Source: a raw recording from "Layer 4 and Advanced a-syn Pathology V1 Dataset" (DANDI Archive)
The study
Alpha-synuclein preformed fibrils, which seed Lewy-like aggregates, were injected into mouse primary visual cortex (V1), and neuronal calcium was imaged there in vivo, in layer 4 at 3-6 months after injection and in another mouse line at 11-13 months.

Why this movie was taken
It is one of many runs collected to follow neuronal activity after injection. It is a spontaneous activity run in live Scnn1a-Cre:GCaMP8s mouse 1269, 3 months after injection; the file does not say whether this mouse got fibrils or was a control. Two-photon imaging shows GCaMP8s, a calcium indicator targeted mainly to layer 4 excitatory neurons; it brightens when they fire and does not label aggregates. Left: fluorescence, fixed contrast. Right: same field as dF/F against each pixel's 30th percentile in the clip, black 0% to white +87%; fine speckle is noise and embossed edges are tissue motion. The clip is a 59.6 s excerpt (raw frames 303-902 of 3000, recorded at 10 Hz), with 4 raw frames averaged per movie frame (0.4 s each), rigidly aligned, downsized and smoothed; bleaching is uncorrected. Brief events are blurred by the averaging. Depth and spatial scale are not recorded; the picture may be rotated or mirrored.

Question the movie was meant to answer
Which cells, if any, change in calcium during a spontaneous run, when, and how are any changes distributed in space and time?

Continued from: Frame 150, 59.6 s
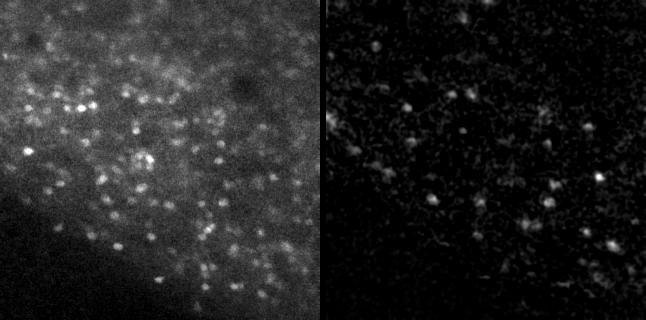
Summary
Layer 4 excitatory neurons of V1 normally receive thalamic input, excite one another locally and are restrained by inhibition. Spiking admits calcium that GCaMP8s reports, and the signal fades as calcium is cleared. In this spontaneous run, neurons mostly fired in staggered bouts. At 0.0 s only a few scattered somata were active. Firing gathered near the dark margin by 10.8 s, appeared in separate interior groups at 11.2 s, then passed to the region between mid-field and the margin by 18.0 s. Part of that region was active together from 22.8 to 23.6 s, fell quiet by 28.8 s and re-engaged at 30.0 s. Neurons beyond the margin's far end and in the adjacent interior brightened at 34.0 s and dispersed cell by cell. Activity was lowest around 42 s, rebounded from 45.2 s and ended in a loose interior group at 57.6–59.6 s. Some cells stayed raised for many seconds, probably through repeated spiking; others flashed briefly, and several returned after silence.

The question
The movie answers this partly. It clearly shows that a changing minority of somata brighten: of about 100 that responded at some point, 1 to 18 were clearly raised in any frame. One margin neuron fired separate bouts near 11, 14.4, 20.8 and 28.0 s. Changes are mostly scattered, with brief regional groupings at 11.2, 23.6, 30.0 and 34.0 s, and no evident population-wide burst or travelling wave. Close neighbours were on average only weakly correlated (about 0.08) and distant cells hardly at all. The number of active cells varied about as much as expected if cells fired independently, although the cluster of onsets at 33.6–34.0 s exceeded that expectation. The diffuse signal, in contrast, rose and fell across the whole field, most sharply at 5.2 s; coherent neuropil calcium is plausible, but focus or illumination is not excluded. The clip cannot establish spike counts or onset order within 0.4 s. Weak and diffuse changes, as at 18.0 and 36.0 s, are uncertain because of motion or focus shifts. Fibril effects cannot be judged without treatment identity and matched controls.

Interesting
First, several margin-side neurons fired together around 23.6 s and again in part at 30.0 s. They could form a recurring ensemble with shared input. Over the clip the adjacent pair correlated at 0.63, and in a visual-stimulation run of the same field at 0.51, both above time-shifted traces; the margin neuron joined more weakly and the fourth cell did not join in the second run. Confidence is moderate for the pair and low for the larger group, which was picked after seeing it; test all runs of this field with neuropil subtracted.

Second, close neighbours often diverged. The touching pair brightened about 1 s apart (45.6, then 46.4 s), and even the correlated pair's lower cell restarted at 22.0–22.4 s with its partner only faintly raised. This suggests different inputs or thresholds. Confidence is moderate for divergence, low for cause; test with unaveraged traces, then single-cell photostimulation or paired recordings.

Third, some cells stayed raised for many seconds. One interior neuron rose at 7.6 s, nearly doubled by 9.6 s, held to about 16 s, then stayed near baseline until a short burst at 48.8 s. Prolonged spiking could reflect behavioural state, weak inhibition or slow calcium clearance, but the same cell's later burst faded within about 2 s, which argues against uniformly slow clearance. Confidence is moderate for persistence, low for mechanism; test with simultaneous electrophysiology, pupil and locomotion records, and identified fibril and control mice.

